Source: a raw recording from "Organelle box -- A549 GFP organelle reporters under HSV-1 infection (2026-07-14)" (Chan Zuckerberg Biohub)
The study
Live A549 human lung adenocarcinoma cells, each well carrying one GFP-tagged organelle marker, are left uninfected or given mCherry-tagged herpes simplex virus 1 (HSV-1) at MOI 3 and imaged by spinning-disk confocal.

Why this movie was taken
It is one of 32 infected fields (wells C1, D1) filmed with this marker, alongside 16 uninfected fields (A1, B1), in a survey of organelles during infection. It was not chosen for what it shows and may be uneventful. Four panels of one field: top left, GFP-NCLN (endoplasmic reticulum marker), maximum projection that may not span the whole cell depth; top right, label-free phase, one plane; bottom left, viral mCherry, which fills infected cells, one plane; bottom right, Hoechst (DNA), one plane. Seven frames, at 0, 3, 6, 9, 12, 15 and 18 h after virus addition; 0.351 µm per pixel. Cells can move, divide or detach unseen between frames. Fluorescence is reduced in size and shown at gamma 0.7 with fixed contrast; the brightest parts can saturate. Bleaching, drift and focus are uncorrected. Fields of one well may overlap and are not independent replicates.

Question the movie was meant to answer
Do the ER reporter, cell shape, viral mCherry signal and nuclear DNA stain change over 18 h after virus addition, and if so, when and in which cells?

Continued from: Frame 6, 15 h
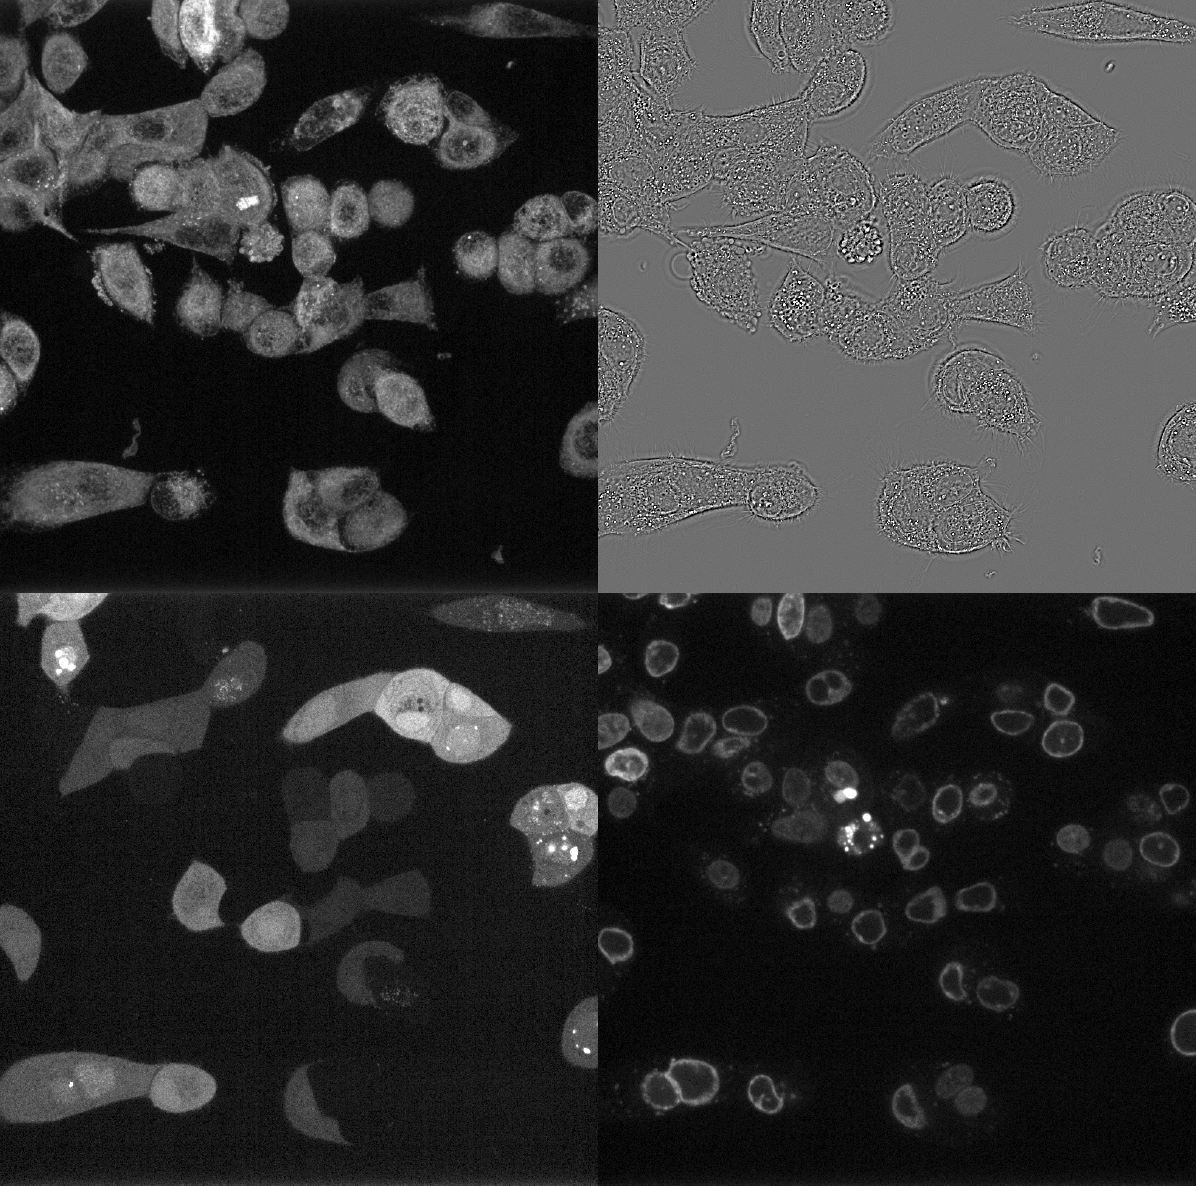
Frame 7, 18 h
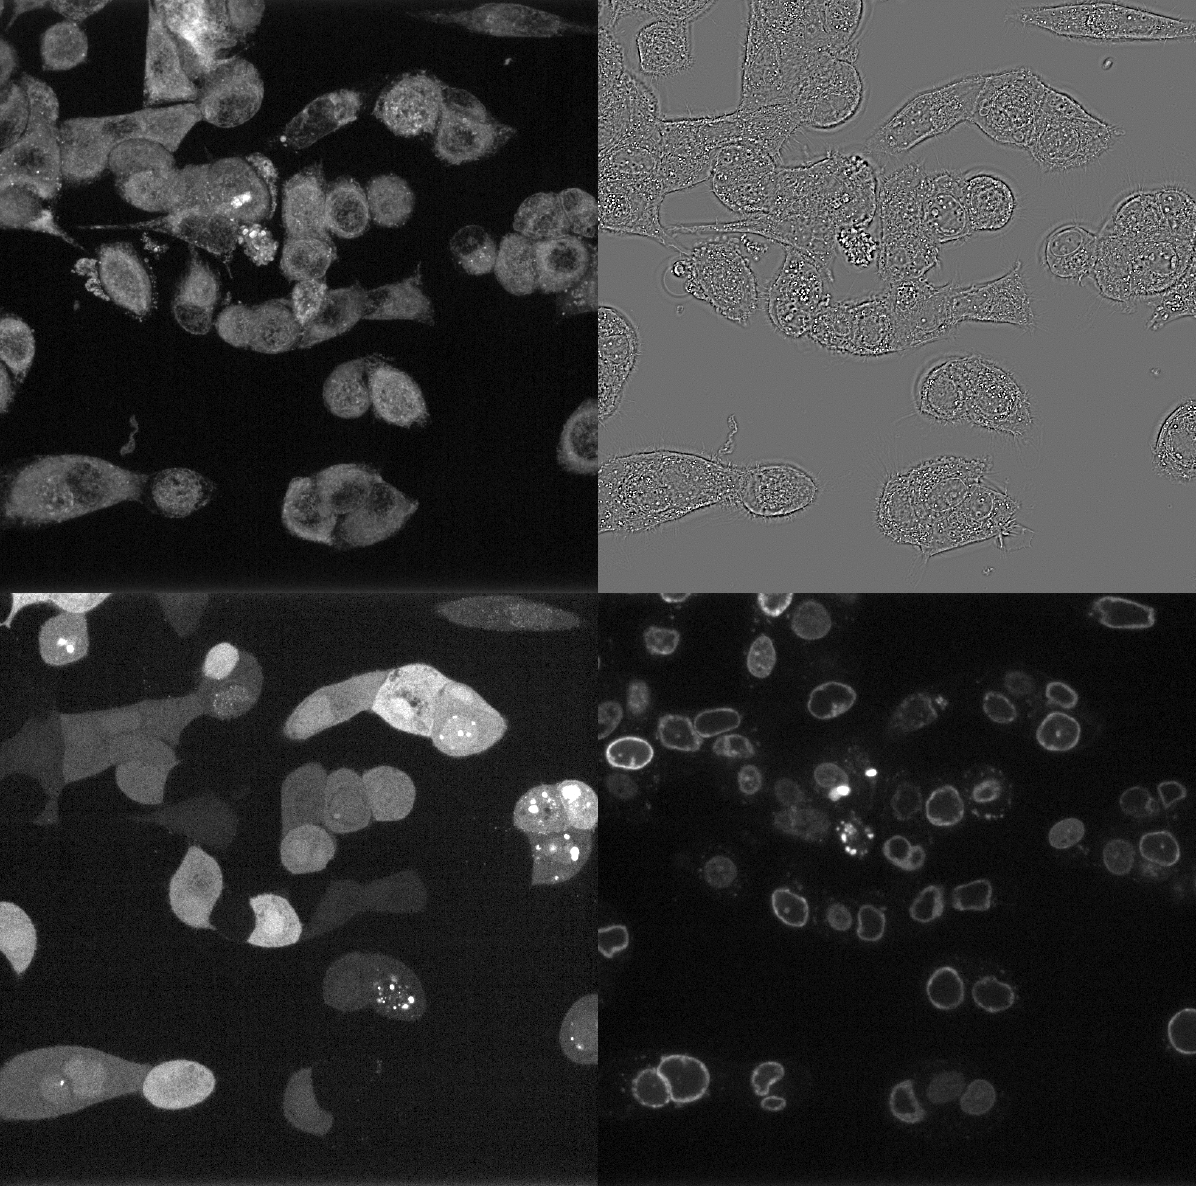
Viral expression is still advancing, and the four contacting cells from the middle of the central island brighten together, supporting similar infection timing. About 35 of roughly 50 cells are now positive. Weak mCherry newly appears in the left island at the field edge and in the tapered cell at that island's lower border, whereas the two presumed daughters below the central island have stayed equally weak since 12 h. A compact bright positive body is again visible at the top of the left island, probably the cell missing earlier, which had left the focal plane. In the pair farther below, the later cell's faint specks have become bright foci over its rimmed nucleus, probably through protein accumulation or coalescence.

Nuclei are also remodelling. The earlier cell of that pair and the left positive cell beneath the central island change from indented to fuller, rimmed nuclei, consistent with expanding replication compartments, though focal plane could contribute. The small lower-left cell's folded nucleus now appears as two separate rimmed profiles, from deep lobing or fragmentation. The lower clump's dark companions still keep filled nuclei.

ER and surface changes remain poor infection markers. A dark cell at the right cluster's edge has its NCLN signal to one side of a bulge that holds its nucleus, and another left of the central island blebs, both with filled nuclei. The small lower-left cell's ER is compact and granular again, so its loosening was not progressive breakdown.

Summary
HSV-1 delivers its DNA to the nucleus and uses the host's transcription machinery there, then relies on ER-made glycoproteins for its envelope. At 0 h, these A549 cells were mostly flat, with widespread NCLN-labelled ER and filled, textured nuclei. By 3 h, one cell had very probably divided, another was probably dying, and a single cell showed mCherry just above background. Viral expression was clear at 6 h in a few cells, reached about sixteen by 9 h and around twenty-five by 12 h, then kept brightening and recruiting late starters, to roughly 35 of about 50 cells at 18 h. This stagger probably reflects differences in virus dose, entry time or cell state.

From 6 h, and commonly from 9 h, infected nuclei changed from filled to a thin DNA rim around a dim interior, probably because expanding viral replication compartments pushed chromatin outward, as other work describes [PMC6832731]. Many cells contracted by 6 h, most before showing mCherry. From 12 h, some infected cells gathered or granulated their ER, while others kept it widespread.

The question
Yes for viral mCherry, DNA and shape; only partly for the ER. mCherry is absent at 0 h, barely detectable in one cell at 3 h and spreads from 6 to 18 h. Rimmed nuclei rise from about one in ten at 0 h to two in three at 18 h, mainly in mCherry-positive cells, while three uninfected fields show no such rise. Two dark cells in the lower clump keep filled nuclei beside a positive neighbour through 18 h. Hoechst also dims in uninfected fields, though less.

Cell cover falls from about 55% to 35% of the field, and falls likewise in two other infected fields, whereas in the three uninfected fields it rises by about 20 percentage points. Contraction is therefore linked to virus exposure, although in a single cell contraction or blebbing does not identify infection. The ER response is uneven and partly reversible at 12, 15 and 18 h, and rounding can mimic it in projection. NCLN dims in uninfected fields too, so its overall loss of brightness is largely not specific to infection.

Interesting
First, chromatin can move before strong diffuse mCherry appears, as in a faint left-island cell at 6 h, the elongated top-right cell at 12 h and the later cell of the lower pair at 15 h. Replication may therefore outrun reporter accumulation. I am moderately confident; frequent imaging with ICP8 staining and a viral polymerase inhibitor would test it.

Second, some cells build bright mCherry foci over the nucleus. In that later cell, faint specks at 15 h became large foci by 18 h, and in the right cluster many small specks at 9 h gave way to fewer large foci by 12 h. They could be viral assemblies or reporter aggregates. The growth is clear but its meaning is not; z-stacks with capsid and replication-compartment staining could distinguish them.

Third, around a dozen cells stay dark at 18 h, although random infection at a true MOI of 3 predicts about 5% uninfected. Some contract, bleb or fragment, yet a cell that blebbed while dark at 12 h was smooth and turning positive at 15 h. Effective dose may be lower, or cells may restrict virus, start late or respond to infected neighbours. I am unsure; viral-genome FISH, ICP4 and caspase staining, and interferon-pathway blockade would help.

